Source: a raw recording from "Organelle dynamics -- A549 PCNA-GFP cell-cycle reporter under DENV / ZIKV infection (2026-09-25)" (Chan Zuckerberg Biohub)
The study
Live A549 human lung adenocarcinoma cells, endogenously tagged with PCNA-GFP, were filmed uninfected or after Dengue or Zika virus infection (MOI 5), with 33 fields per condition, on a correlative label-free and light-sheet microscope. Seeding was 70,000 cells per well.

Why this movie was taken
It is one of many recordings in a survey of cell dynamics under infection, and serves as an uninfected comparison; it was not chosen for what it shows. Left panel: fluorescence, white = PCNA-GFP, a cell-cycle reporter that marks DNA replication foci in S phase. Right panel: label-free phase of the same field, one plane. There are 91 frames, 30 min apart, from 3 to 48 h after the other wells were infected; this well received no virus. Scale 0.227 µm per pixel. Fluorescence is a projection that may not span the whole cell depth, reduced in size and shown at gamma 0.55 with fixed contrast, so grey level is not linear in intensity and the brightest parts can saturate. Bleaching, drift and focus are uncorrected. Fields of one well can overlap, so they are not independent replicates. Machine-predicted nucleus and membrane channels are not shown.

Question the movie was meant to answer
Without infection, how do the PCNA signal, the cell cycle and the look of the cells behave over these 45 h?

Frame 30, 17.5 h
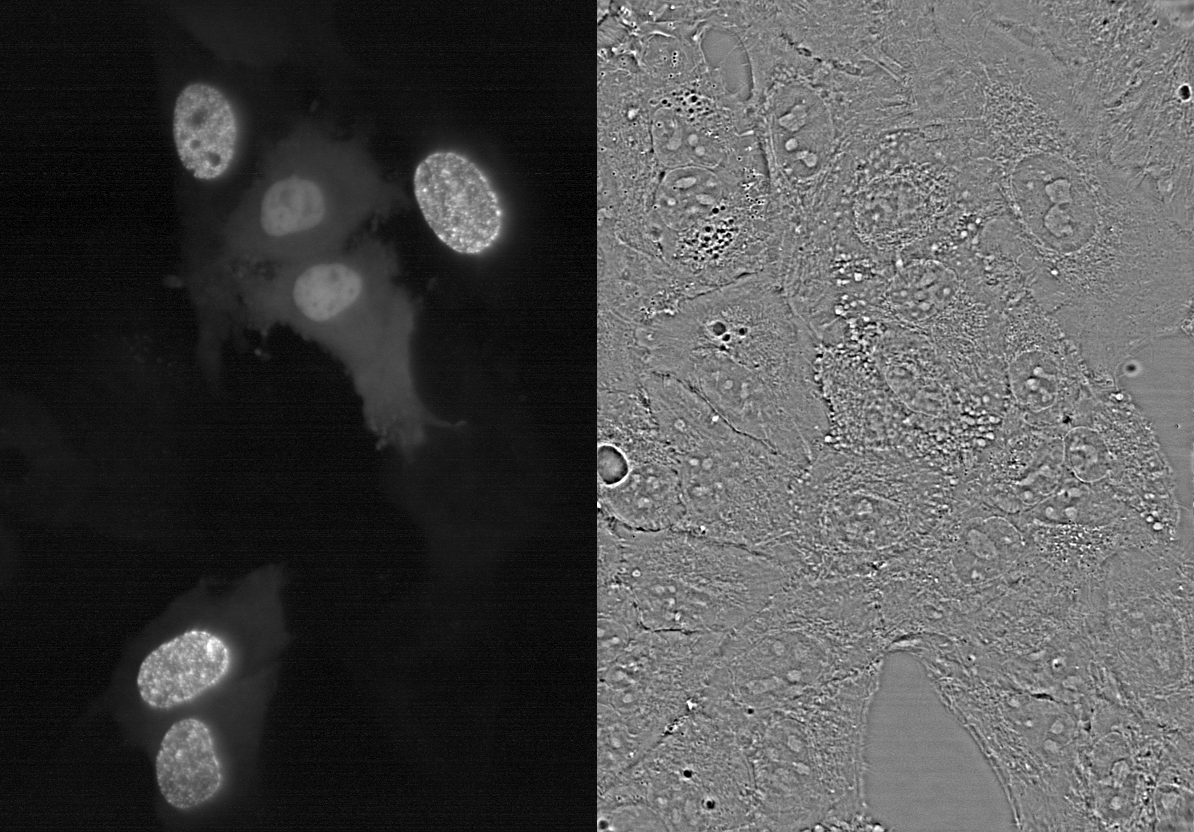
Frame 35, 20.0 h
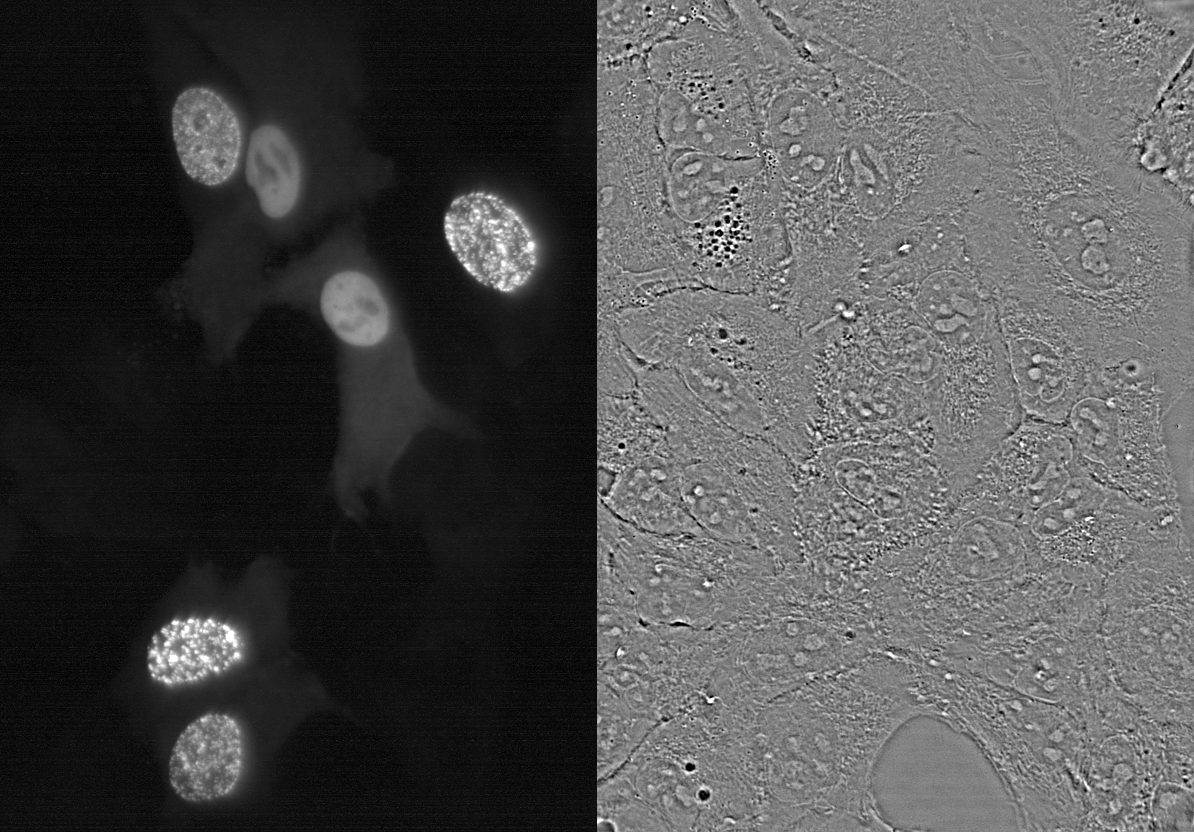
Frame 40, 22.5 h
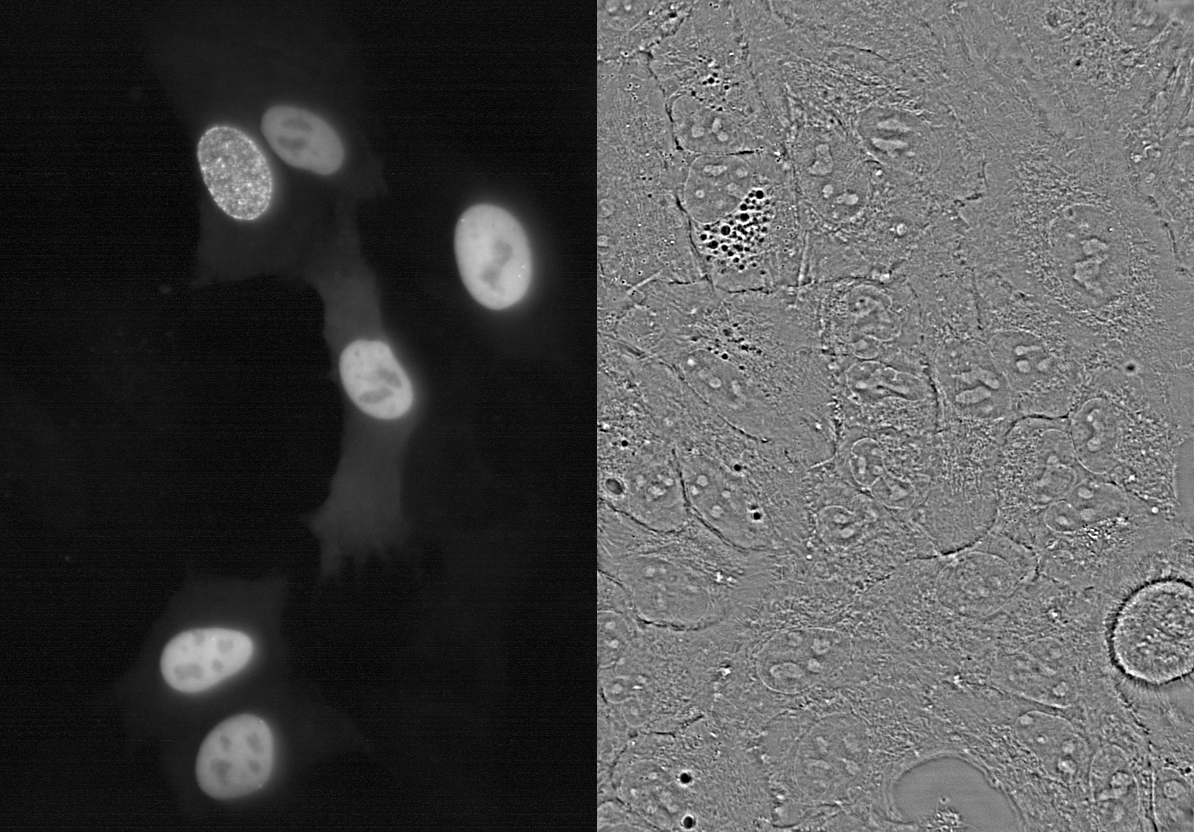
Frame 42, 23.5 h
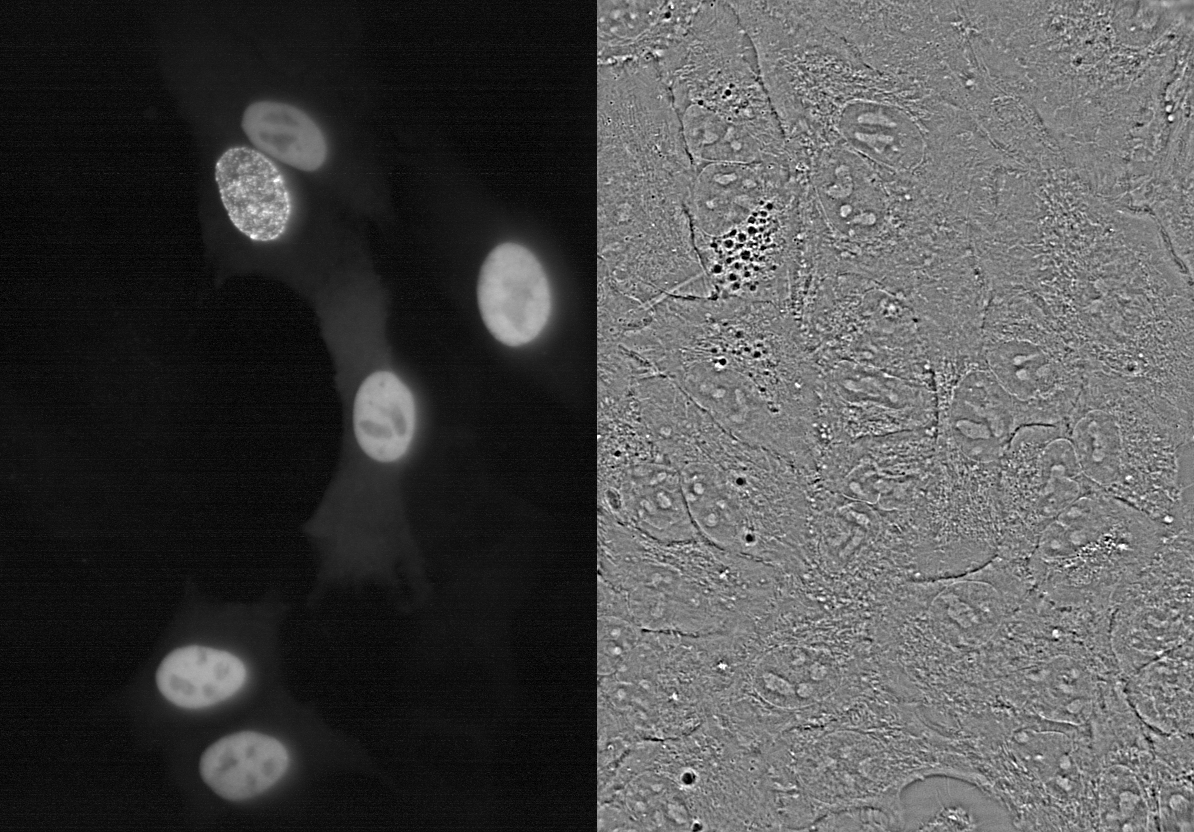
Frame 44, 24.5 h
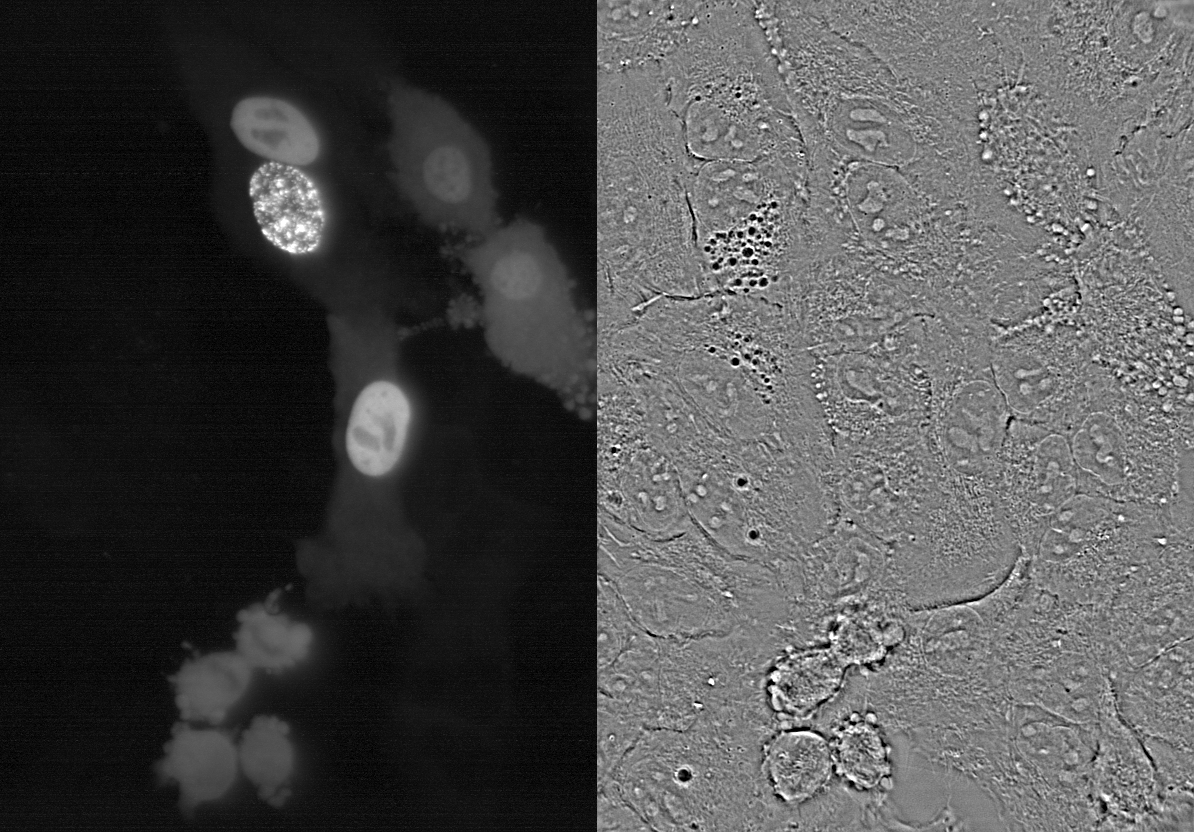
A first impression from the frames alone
Sisters with opposite fates differ in nuclear PCNA within hours of birth, before either could be classed by replication. Seen: the nuclei look alike at 17.0-18.0 h. From about 20-23.5 h the lower nucleus is visibly brighter than the upper, and it is clearly brighter at 27.0 h. The lower one loads PCNA at 28.5-29.0 h and divides by 45.0 h, while the upper stays smooth to 48.0 h, about 31 h after birth. Known: E2F drives PCNA transcription, and p21 inherited from a stressed mother can hold one or both daughters in G1. Inference: the early PCNA gap may read out an unequal commitment decision some 5-9 h before S phase. It is not a universal rule here, because the first gap-side nucleus to replicate was not obviously the brightest. The display is also nonlinear and the upper cell lies nearer the field edge.

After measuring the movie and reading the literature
Uneven lighting inflates a sister-cell brightness gap
Two sister cells met different fates, one copying its DNA and dividing while the other showed no DNA copying for 31 hours, but roughly half of their early brightness difference is attributable to the image being dimmer near its top, and the rest is not shown to forecast fate in other sister pairs.

What cannot be tested comes first: there is no raw volume, flat-field image, CDK2 reporter or p21 stain, so the cause of any true PCNA difference, and commitment itself, remain untested.

Seen: a central cell in this uninfected field divides at about 17 h. Its lower daughter starts DNA replication at 12 h and divides again. Its upper daughter shows no replication foci through 31 h, although its nucleus is cut by the top edge from about frame 67. This is one pair.

The first reader saw the sisters start alike and the lower one brighten later. On linearised signal they already differ by 1.36-fold at 0.5 h, reaching 1.9 at 5.5 h and 2.4 at 11.5 h.

Part of that comes from position. Without this pair, 23 of 25 nuclear tracks near the top and 7 of 7 near the bottom are brighter on the side facing mid-field, against 15 of 27 in mid-field; nuclei also change brightness as they move. A weakening light sheet would do this, but tilt or focus is not excluded. The image is a projection, so nuclear depth and thickness can also alter brightness. Correcting for height leaves a ratio of about 1.2 to 1.3 over the first 2 h, 1.34-1.41 at 5.5 h (bootstrap range 1.11-1.74) and 1.5-1.6 at 11.5 h. About half of the log gap after 2 h is removed. The size is uncertain: one fit without the main movie removes only a fifth. Every bootstrap interval excludes equality, so the gap does not vanish, and that counts for the first reader.

Does the remainder forecast fate? In eight scorable pairs the sister brighter early replicated first in five, one of them by a single frame; one pair tied and two were reversed. That is not distinguishable from chance. The clearest reversal is in another field: the sister brighter by 1.2-fold early and 1.5-fold at 9 h replicated 8.5 h after its dimmer sister. A further pair, equal at 2-4 h, had one sister replicate and the other not by the end of filming. A weak bias is possible; a useful early readout is not shown.

The nearest opened paper, PMC5464964, reports endogenous PCNA falling on cell-cycle exit and rising toward S phase, with many sisters diverging in G1; PMC5364389 links unperturbed arrest to p21 and inherited damage. What is left is an A549 example of known asynchrony, and a caution that PCNA intensity in these six opened movies should be corrected along the vertical axis before cells are compared.

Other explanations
1) Early PCNA reads out commitment. For: residual gap in this pair; 5 of 8 pairs agree. Against: F and H2 reversed, G1 equal (1.00 at 2-4 h) yet opposite outcome, B gap 1.36-1.44 with S onset at 5.0 and 5.5 h, and here the gap is present at 0.5 h. Not excluded as a weak bias; about 0.12 as a useful predictor. 2) Unequal inheritance or thickness/depth in the projection. For: at frame 30 L's cytoplasm ring is also brighter (77 against 60), nucleus/cytoplasm 3.1 against 3.0. Against: ring values share the position effect; untested without the volume. About 0.5 as contributor. 3) Known PCNA loss on cell-cycle exit in U. For: corrected U still falls (312 to 219, or 328 to 279). Against: size depends on the correction and on edge extrapolation; 31 h without S phase is not proof of quiescence. About 0.4 as late contributor. 4) Tilt or defocus across y rather than light-sheet illumination: not separable here; either would distort the comparison. 5) Bleaching: shared by both, cannot make the gap. 6) Identity swap: not seen at frames 40-46.

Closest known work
Nearest: PMC5464964 (opened, passages). Endogenous mRuby-PCNA, mainly RPE-1: nuclear PCNA falls in cells leaving the cycle and rises toward S phase; 68% of sisters develop different cyclin D1 kinetics and G1 lengths despite nearly equal inherited cyclin D1. Same: PCNA as a proliferation/quiescence marker, diverging sisters. Differs: starvation or confluence; no test of early sister PCNA difference in passages read. What is left as new: only an A549 example plus an inconclusive 8-pair comparison. 
PMC5364389 (opened, passages): RPE-1; sister G1 lengths correlate (R=0.53), only one sister has a 53BP1 focus in 29% of mitoses, 22% of cells in that line arrest in G1. Same: unperturbed, partly discordant sisters; differs: damage/p21 as predictor. 
PMC11311332 (opened, passages): PCNA rises gradually from the start of G1 in HeLa; no sister comparison seen. 
PMC9511499 (opened, PCNA passages): PCNA falls along an arrest trajectory; field illumination corrected. 
PMC8703172 and PMC10359942: not opened, abstract openings only; asynchronous proliferation-quiescence decisions, and daughter fate from mother p21 under glucose withdrawal.

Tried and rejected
My first version said 'most' of the gap was optical; the log-scale figures and a check support only about half, so that is withdrawn, and the class 'artefact' with it. A check failed (seed offset). A check had a bounding-box error and is discarded. Empty background gave no usable flat field. Correction uses y only; x was not corrected. Pairs left out of the count: D (only two frames, texture track missing for one sister; corrected right/triangular 0.87-0.94, triangular loads first by eye about frame 59-60, so weak agreement), E (right loads, left stays smooth by eye; not measurable), I (corrected 1.02-1.16 at 2-4 h, brighter loads 1 h later, so against; at the edge), K (lobed, untracked). H2 kept as reversed (1.07-1.15 at 2-4 h; 9.0 against 7.5 h) although its correction at y>550 is uncertain. G2's advantage is small: 1.14 at 2-4 h, 1.04 at 4-6 h. G1's texture onset (12.5 h) follows a tracking gap; by eye it is about 10.5 h. F's early part was remeasured by another threshold, with partial masks.

